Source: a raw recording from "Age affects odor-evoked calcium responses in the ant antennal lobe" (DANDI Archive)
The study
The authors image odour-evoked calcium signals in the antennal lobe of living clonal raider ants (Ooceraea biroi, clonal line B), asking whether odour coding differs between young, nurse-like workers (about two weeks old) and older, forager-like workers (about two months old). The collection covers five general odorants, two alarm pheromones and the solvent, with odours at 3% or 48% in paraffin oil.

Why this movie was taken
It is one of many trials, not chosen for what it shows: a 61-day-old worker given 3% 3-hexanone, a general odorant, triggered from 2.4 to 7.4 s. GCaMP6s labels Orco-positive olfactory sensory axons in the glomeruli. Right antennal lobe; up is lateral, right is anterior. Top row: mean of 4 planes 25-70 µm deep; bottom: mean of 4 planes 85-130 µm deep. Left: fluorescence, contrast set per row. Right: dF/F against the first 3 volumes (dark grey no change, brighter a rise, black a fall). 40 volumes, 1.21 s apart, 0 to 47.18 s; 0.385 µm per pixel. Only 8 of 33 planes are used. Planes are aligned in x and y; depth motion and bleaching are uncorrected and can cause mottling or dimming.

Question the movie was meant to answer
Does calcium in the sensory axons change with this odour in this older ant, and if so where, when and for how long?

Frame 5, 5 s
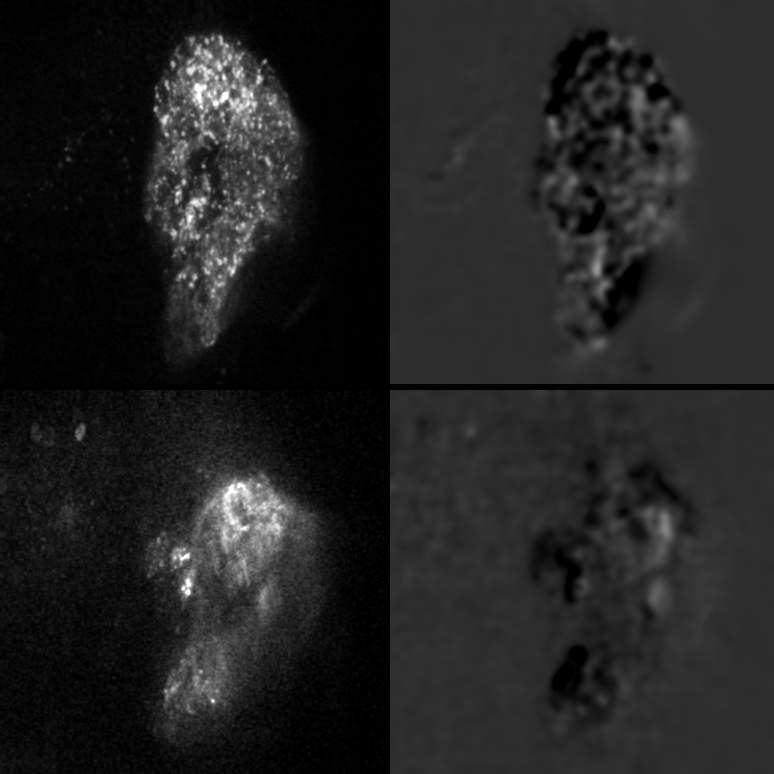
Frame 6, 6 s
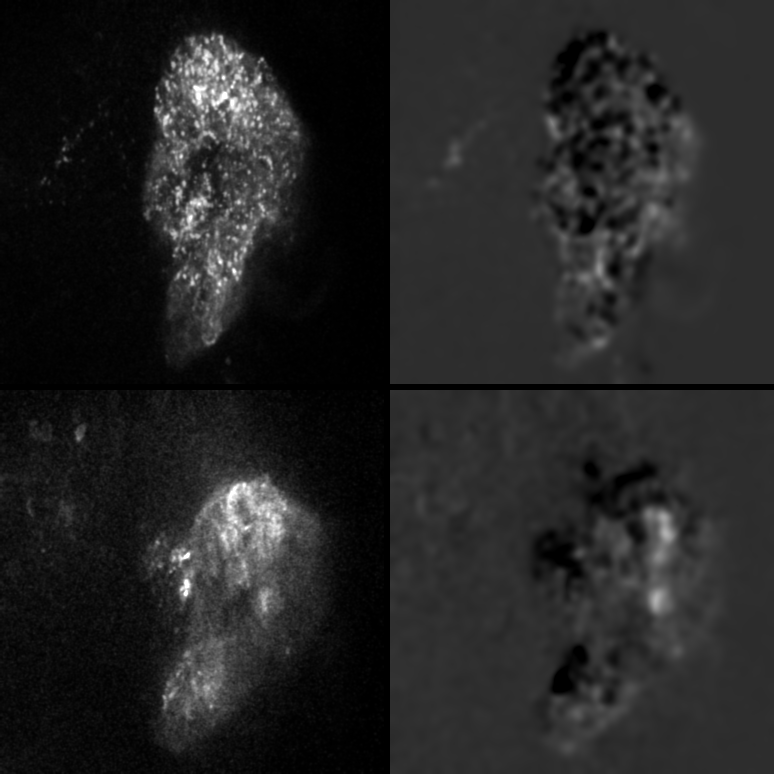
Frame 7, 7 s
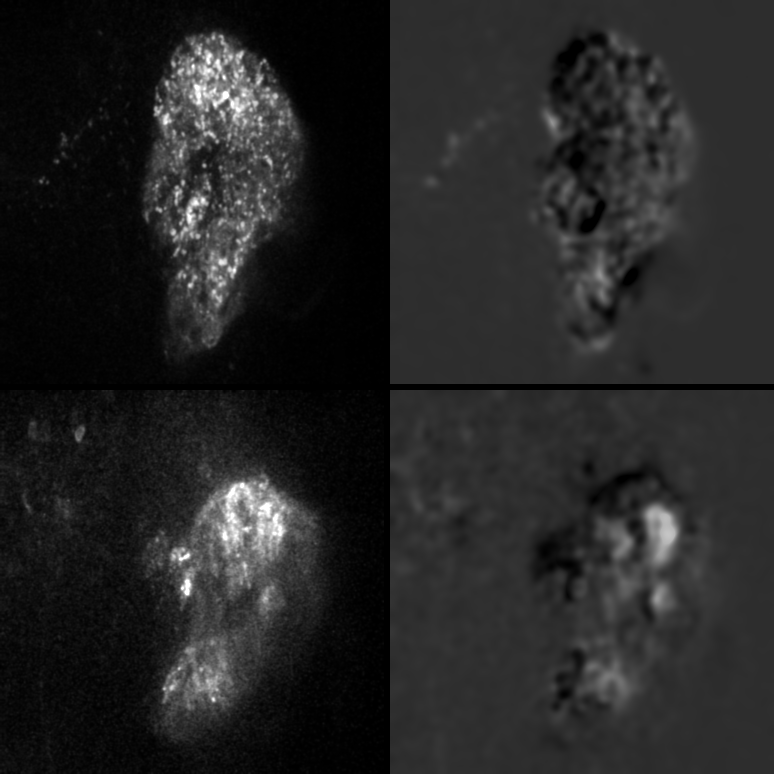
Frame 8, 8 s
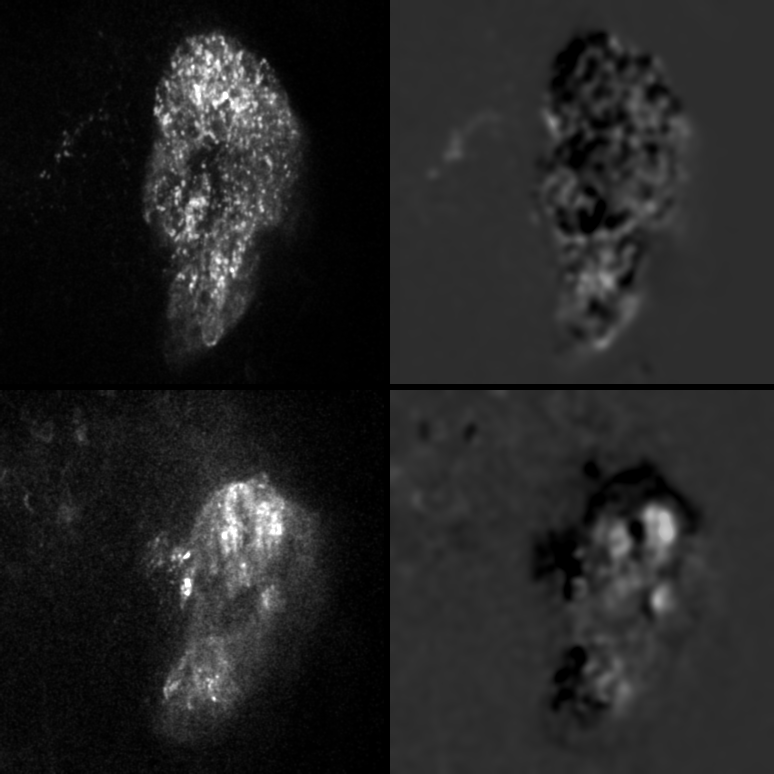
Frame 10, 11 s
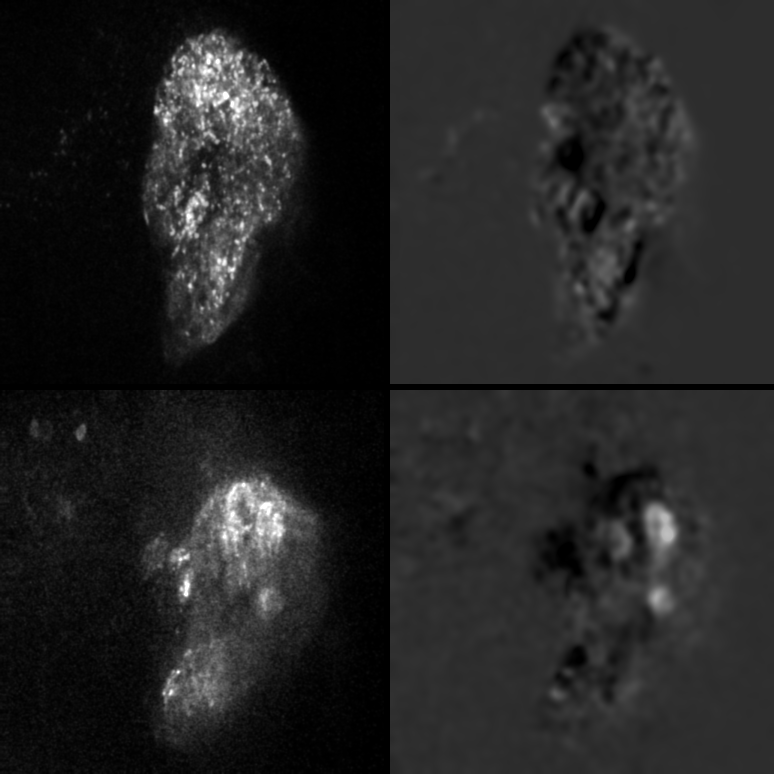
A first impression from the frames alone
Thin labelled processes outside the glomeruli brighten in place with the odour and clear faster than the deep terminals. Frames: a faint streak is visible in dF/F by 5 s, in the same volume as the first deep foci. It peaks near 8 s at about two and a half times rest (value from the notes), fades through 10-13 s and is gone by about 15 s. Its layout does not change, and later lurches at 29 and 36 s do not bring it back, so displacement is a weak explanation. The notes say it recurs in this ant's second 3-hexanone trial and not with ethanol. Established: Orco-positive axons should end in glomeruli, so a strong signal outside the lobe outline is not explained by the background. Inference: these may be sensory axons of passage, a small outlying glomerulus or other labelled processes. Their quicker clearance may reflect firing that tracks the odour, with terminals clearing calcium more slowly.

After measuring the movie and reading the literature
Fibres outside ant smell centre respond to odour
In two of three older clonal raider ants given the odour 3-hexanone, faint labelled dots in brain tissue behind the smell centre brightened for a few seconds, suggesting that a line said to label only sensory nerve cells also lights up odour-responsive fibres elsewhere, though what those fibres are is unknown.

Three tests that would settle this could not be run: a solvent trial, a calcium-insensitive channel and tracing through single planes. What follows is narrower for that.

The ants carry a calcium sensor described as specific to olfactory sensory neurons, whose axons should glow in antennal lobe glomeruli. This ant also has a thin row of puncta in tissue posterior to the lobe, faint at rest and conspicuous in raw fluorescence during 3-hexanone. Ring-subtracted fluorescence starts rising at 4.8 s, reaches 4.7 times rest at 8.5 s and is half gone by about 11 s.

The rise appears in 3 of 4 hexanone movies and 2 of 3 ants. The same ant's second trial peaks in the same window; a second old ant shows a similar row and scattered puncta. A third, with little label there, does not respond. One ethanol trial in the main ant shows a decline, and one young ant given an alarm pheromone shows no clear response.

Focus is the serious rival. Late frames matched in lobe texture have string values of 6-13 against 74-98 in frames 7-9, and the second ant passes the same test. But lobe texture does change during the odour, matched frames also under-predict the string before its rise by 2-4 fold, and in the ethanol trial the row returns at 37 s to two thirds of the odour peak without odour. In the second trial only the peak frames exceed every no-odour frame. I put a real response at about 80%. Averaging four planes could join pieces from different depths into one apparent row, but would not itself brighten them.

What the row is remains open. The first reader favoured sensory axons of passage. Deeper planes show cell-sized, ring-shaped bodies outside the lobe in 2 of 4 ants, and a branching clump beneath the row, suggesting some central expression. Yet no connection is traceable, the bodies and clump in this ant do not clearly respond, and bodies and responses do not go together across ants.

The row clears sooner than six deep foci in both trials of this ant. Drift below rest flatters that, and the axon-versus-terminal mechanism is untested.

The source paper measures only the lobe; no passage found describes this, and the line's original paper was unavailable. Spurious central label is known in a mosquito Orco-QF2 line, and odour responses in second-order neurons beyond the lobe in bees. What is left as new is modest: an odour-timed signal outside the lobe in a line treated as sensory-only, in two ants.

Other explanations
1. Identity rival: Orco sensory axons of passage or an outlying glomerulus (about 35%). For: the line is meant to label these; kinetics follow the stimulus. Against: the row is separated from and posterior to the lobe, and other bodies outside it are labelled; no link to lobe or nerve can be traced. Remaining identity, about 15%: glia, haemocytes, surface or other processes.
2. Focus shift as the whole cause (about 15%). For: lobe texture changes with the odour in main; string visibility reaches 64 in ethanol without odour; the string moves relative to the lobe; matching under-predicts rest 2-4 fold. Against: the two hexanone peaks (98, 92) exceed all no-odour frames sampled and fall in frames 7-8 both times; a second ant repeats it in matched frames; late frames 20-22 with similar lobe texture stay at 10-13; the later lurches do not bring the string up.
3. Airflow, or response to any odour. The same valves with ethanol gave no rise, but n = 1 and the string was drifting down in that trial, which could mask a small response. No paraffin-oil movie.
4. Display, dF/F, projection or averaging (under 3%). The rise is in raw fluorescence. Each row averages four planes 15 µm apart, so the string could be one plane, or pieces at several depths projected into one apparent row; that affects its shape and continuity. Averaging would dilute a brightening rather than create one, except through depth motion (rival 2). x-y alignment can move puncta but not raise them several-fold.

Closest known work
Nearest opened: PMC11265976: same recordings, odour and line; responses analysed only within the lobe. What is left as new is an odour-timed signal outside it, in 2 of 3 ants.
PMC11917485 (opened): Aedes orco-T2A-QF2 with a 3xP3 marker gave spurious label across the central brain, removed by excising the marker. Same: unintended central label in an Orco-QF2 line. Differs: mosquito, marker-dependent, anatomy only; the ant line uses ie1-DsRed. It also shows orco+ axons in the subesophageal zone.
PMC13692247 (opened, passages): clonal raider ant larvae, established Orco reporter; neurons project via subesophageal ganglion to deutocerebrum. Differs: larva, no odour imaging.
PMC13733831 (opened, abstract only): spontaneous activity in pupal sensory neurons with GCaMP6s; not extra-lobar odour responses.
PMC3824823 (opened, passages): honeybee output tracts and odour-evoked calcium in projection-neuron boutons, so odour responses outside the lobe are ordinary for second-order neurons; there cells were dye-loaded.
PMC5063964 (not opened; abstract): Anopheles Orco neurons reach the antennal lobe and, from the labella, the subesophageal zone.

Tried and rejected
Fixed-mask intensity alone in the second trial: the string shifts a few px (fixed 65 versus shift-tolerant 90 at frame 6), so a shift-tolerant measure was used; it is biased upward, equally in all frames.
Local non-string puncta as depth gauge: correlations (0.3-0.6) too low to be decisive, and some matches were ethanol frames with bright strings.
Odour response in extra-lobar bodies and deep clump of the main ant: none clear; bodies fluctuate or fade.
Ethanol 'deep foci' from the peak finder: noisy dim pixels, not interpreted.
Line paper: not readable. Searches 21, 26, 29, 31, 36, 37 showed no report of extra-lobar odour responses in this line.
Could not be run: single-plane tracing, solvent trials, calcium-insensitive channel, co-stain. After the final check no analysis call remained, so counts and limits were revised from existing results.

